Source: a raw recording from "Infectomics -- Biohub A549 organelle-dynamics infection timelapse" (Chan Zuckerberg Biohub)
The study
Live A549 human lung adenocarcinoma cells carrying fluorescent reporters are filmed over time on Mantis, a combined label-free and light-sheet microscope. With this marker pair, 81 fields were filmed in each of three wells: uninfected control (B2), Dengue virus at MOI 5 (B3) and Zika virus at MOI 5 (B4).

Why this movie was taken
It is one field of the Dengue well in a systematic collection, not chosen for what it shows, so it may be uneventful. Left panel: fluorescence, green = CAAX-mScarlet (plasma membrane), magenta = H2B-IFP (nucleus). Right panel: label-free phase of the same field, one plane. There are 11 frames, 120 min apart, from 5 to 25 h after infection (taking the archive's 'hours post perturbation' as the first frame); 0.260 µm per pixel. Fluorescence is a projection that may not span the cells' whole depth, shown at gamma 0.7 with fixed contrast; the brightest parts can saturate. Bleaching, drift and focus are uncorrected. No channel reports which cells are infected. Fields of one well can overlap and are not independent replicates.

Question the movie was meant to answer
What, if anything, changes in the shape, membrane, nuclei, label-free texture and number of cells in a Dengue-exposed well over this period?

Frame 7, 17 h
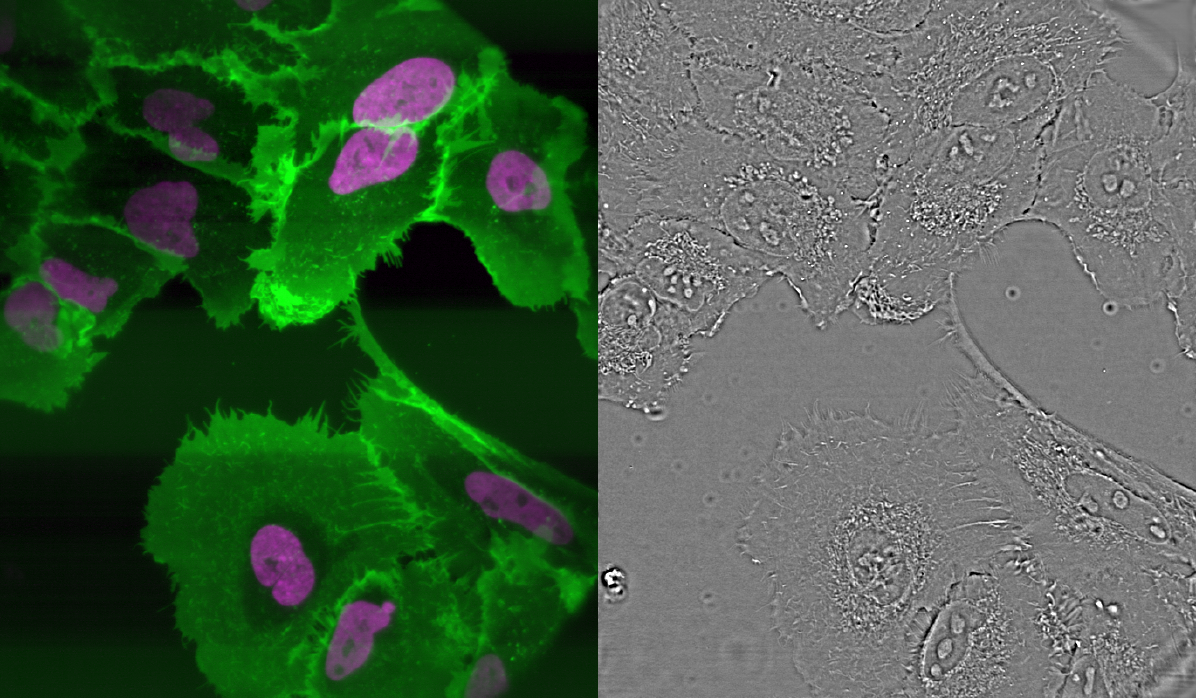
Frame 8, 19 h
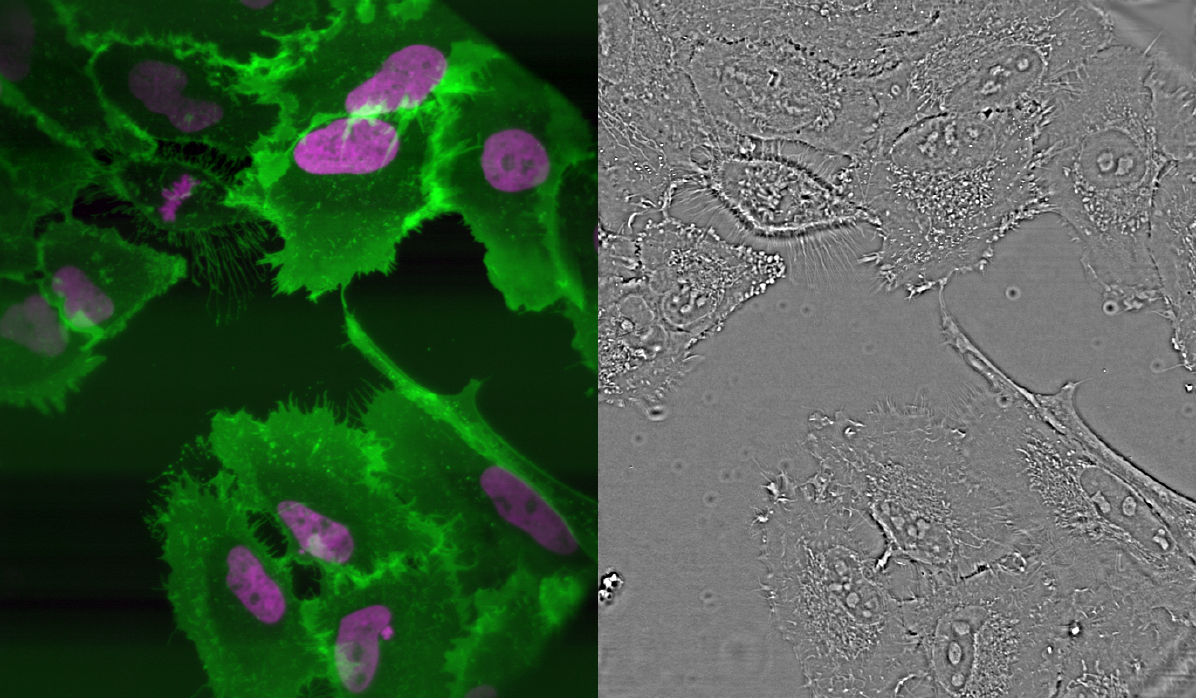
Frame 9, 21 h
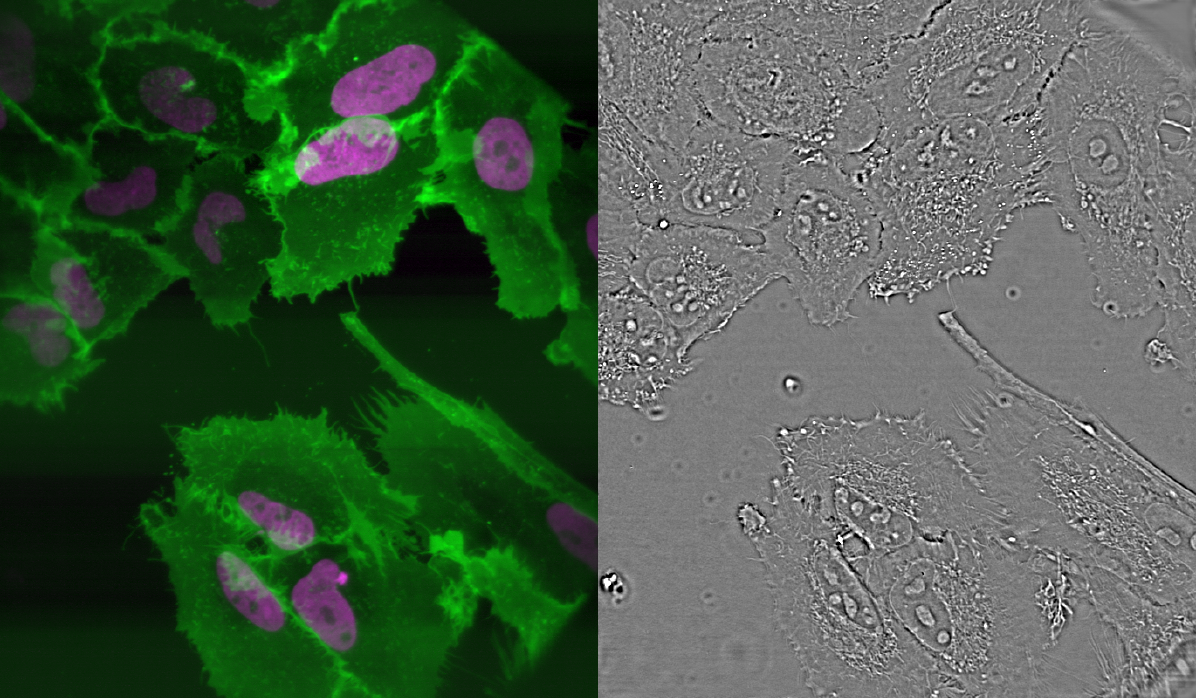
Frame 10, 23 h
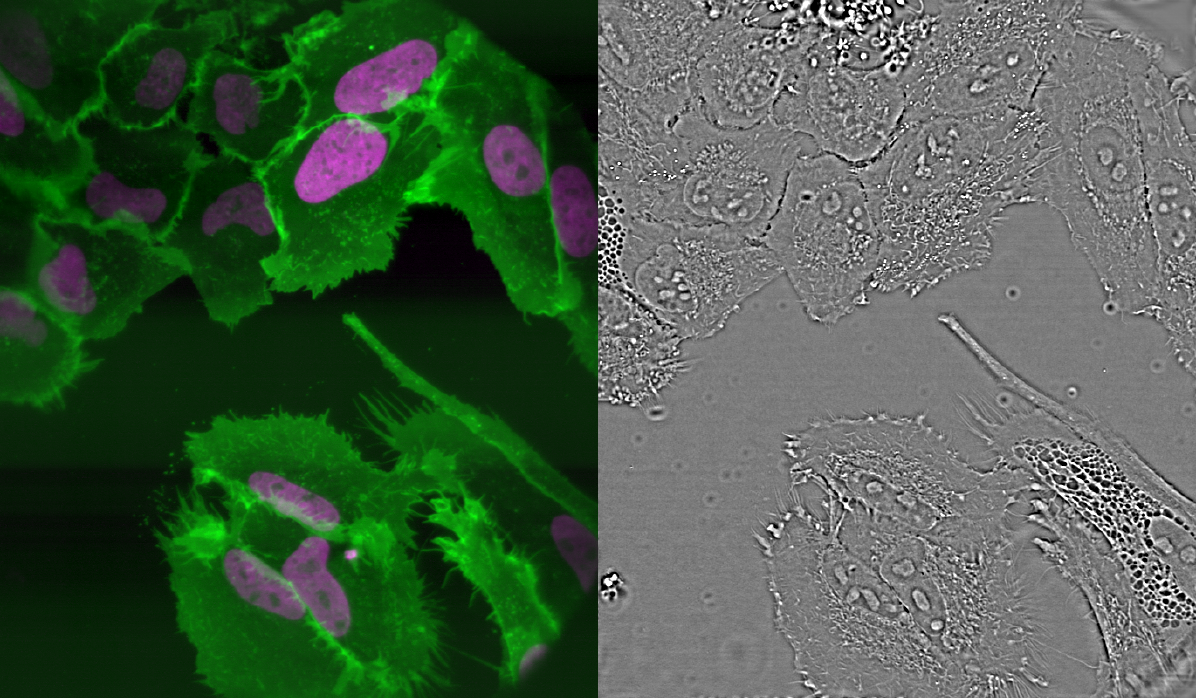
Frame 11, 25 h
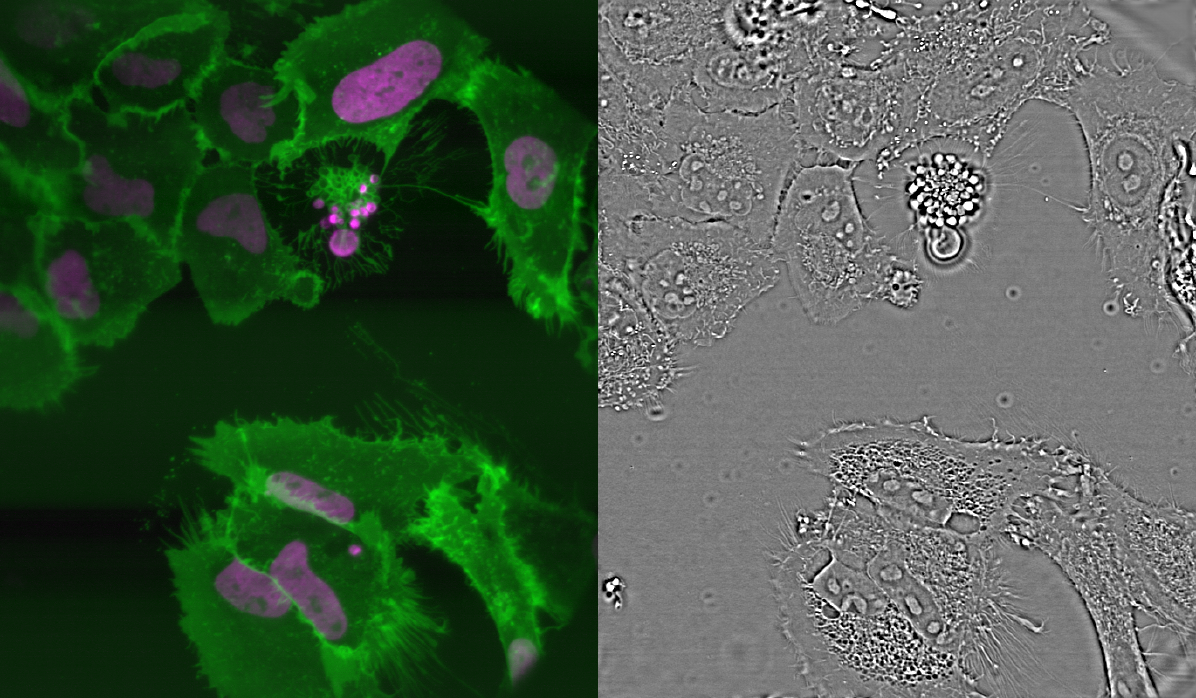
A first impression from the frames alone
Cytoplasmic foam appears late, apparently clears within two hours, and then appears in different cells. At 23 h phase-dark vacuoles pack the cytoplasm of two separated cells that were granular at 21 h. At 25 h both regions look finely granular again, while two lower-left cells that were granular at 23 h are now foamy. All the foamy cells whose bodies are in view stay spread, with intact nuclei. From other work, flavivirus infection and ER stress can swell ER, but endosome swelling or osmotic stress can look the same. My inference is a reversible pulse of vacuolation, either asynchronous between infected cells or set off by an event across the well. The single phase plane could hide vacuoles that shift in depth, and the first foamy cell lies partly outside the field at 25 h.

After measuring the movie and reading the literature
Foamy cytoplasm appears late in dengue-exposed cells
Late in one dengue-exposed culture, two flat, living lung cells filled with fluid-looking bubbles and two neighbours did so two hours later; the bubbles seemed to be gone from the small part of one early cell that was still in view.

Three tests that would settle this could not be run: the overlapping field, the other phase planes, and any marker of infection or organelle. What follows is therefore a description of a few cells in one well.

At 21 h after dengue exposure the cells are flat, with granular cytoplasm around the nucleus. At 23 h two cells, a broad one at lower right and one cut by the left edge, are filled with dark, closely packed compartments about one to two micrometres across, while neighbours in the same plane look unchanged. Dark area rises from 4.7% to 26.7% in the broad cell and from 2.7% to 20.8% at the left edge. At 25 h two other cells, in the lower-left group, are foamy and a third is mildly so. The nuclei in view are intact and the cells stay spread.

Clearing rests on part of one cell. The broad cell moved towards the edge; a 13 µm strip beside its faint nucleus is sharp and granular, with dark area 9.7%, like non-foamy cells in that frame (9.4%) but twice its own earlier value. Segmentation did not recover its nucleus at 25 h. The left-edge cell cannot be re-identified. A third foamy cell, in B3_001002 of the same well, is still foamy at 25 h. So of three foamy cells, one seems partly cleared, one persists and one is unknown.

I saw no spread foamy cell in the late frames of two uninfected fields or one Zika field. My detectors miss fine foam and fire on granular edges, so this is no measured difference, and a viral cause is untested.

The phase image is one plane, and plane and field limits could produce the apparent clearing. They could not easily produce the foam itself, which is confined to cell bodies and skirts nuclei. The fluorescence projection can hide membrane rims: I saw none, yet phase and CAAX correlate positively in some foamy areas and equally in non-foamy ones. ER, endolysosomes and macropinosomes all remain possible.

One simultaneous well-wide shock fits poorly, since neighbours foam two hours apart; stress from imaging or virus does not need to be simultaneous. The cell that fragments at 25 h was not foamy at 23 h, but foamy cells are not followed further.

There is no source paper. Flavivirus vacuolation is known, usually on the way to death; the nearest reversible case that I opened is BK polyomavirus. What is left as new is a possible rapid clearing in one partly visible cell.

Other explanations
1. Persistent foam that only seems cleared, because the vacuolated part left the field or the plane: about 45% for the broad cell. For: most of it is outside at 25 h, and the B3_001002 cell stays foamy. Against: its visible perinuclear strip is sharp and granular. The left-edge cell is undetermined.
2. Osmotic, imaging or light stress unrelated to virus: about 35%. For: fast onset, late frames, main field sparse. Against: neighbours in the same field and exposure are unaffected in the same frame. Cells may still differ in sensitivity. The 2 h offset argues against one simultaneous well-wide event.
3. Endosome or macropinosome swelling rather than ER, as in polyomavirus vacuolation: about 35% as the organelle. For: round compartments. CAAX is inconclusive both ways.
4. Early death (paraptosis-like): about 20%. The cell that fragments at 25 h was not foamy at 23 h, but no foamy cell is followed beyond 25 h, so later death is untested.
5. Reconstruction or display artefact: below 3%. The foam stays within cell bodies and skirts nuclei.

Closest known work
Nearest opened: PMC11581322 (passages). BK polyomavirus causes transient vacuolation in a fraction of living kidney cells, with endo-/lysosomal vacuoles. Same: virus-exposed, patchy, reversible. Differs: other virus and cell type, hours to about a day.
PMC6971992 (passages): review citing Monel et al. 2017 (not opened) for ER-derived vacuoles by time-lapse in Zika-infected cells, ending in paraptosis-like death. Same: flavivirus, vacuole-filled cytoplasm. Differs: Zika, progression to death.
PMC7508361 (passages): Zika-infected myoblasts with vacuolation by electron microscopy, not followed over time.
PMC5342458 (passages): review; lists dengue among vacuolating flaviviruses, treats virus-induced vacuolation as mainly irreversible, with SV40 transient.
PMC9640912 (keywords only): live ER reporter in dengue infection; no hit for vacuole, dilation or swelling.
PMC8121593 (abstract opening, not opened): dengue-exposed blood monocytes vacuolate.
Left as new: only a possible 2 h clearing in one partly visible dengue-exposed epithelial cell.

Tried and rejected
Dark-blob density over six movies: found the 23 h foam (30) and the B3_001002 cell (23, 21), but scored the 25 h foam only 13, below non-foam hits of 19 and 17 in B2 (judged false by eye). It therefore cannot show absence of fine foam. Nuclear-ring dark fraction: highest values were in B4 and in dying cells or folds, not in foam; not used for rates. Whole-image registration was unreliable (correlations 0.03-0.1). CAAX-phase correlation: inconclusive, with some positive values. Background-SD check: its region was crossed by cells in some frames, so it is not a focus test. Not run: blind scoring, neighbour-field tracking, other planes, two unopened B3 fields and one unopened B2 field.

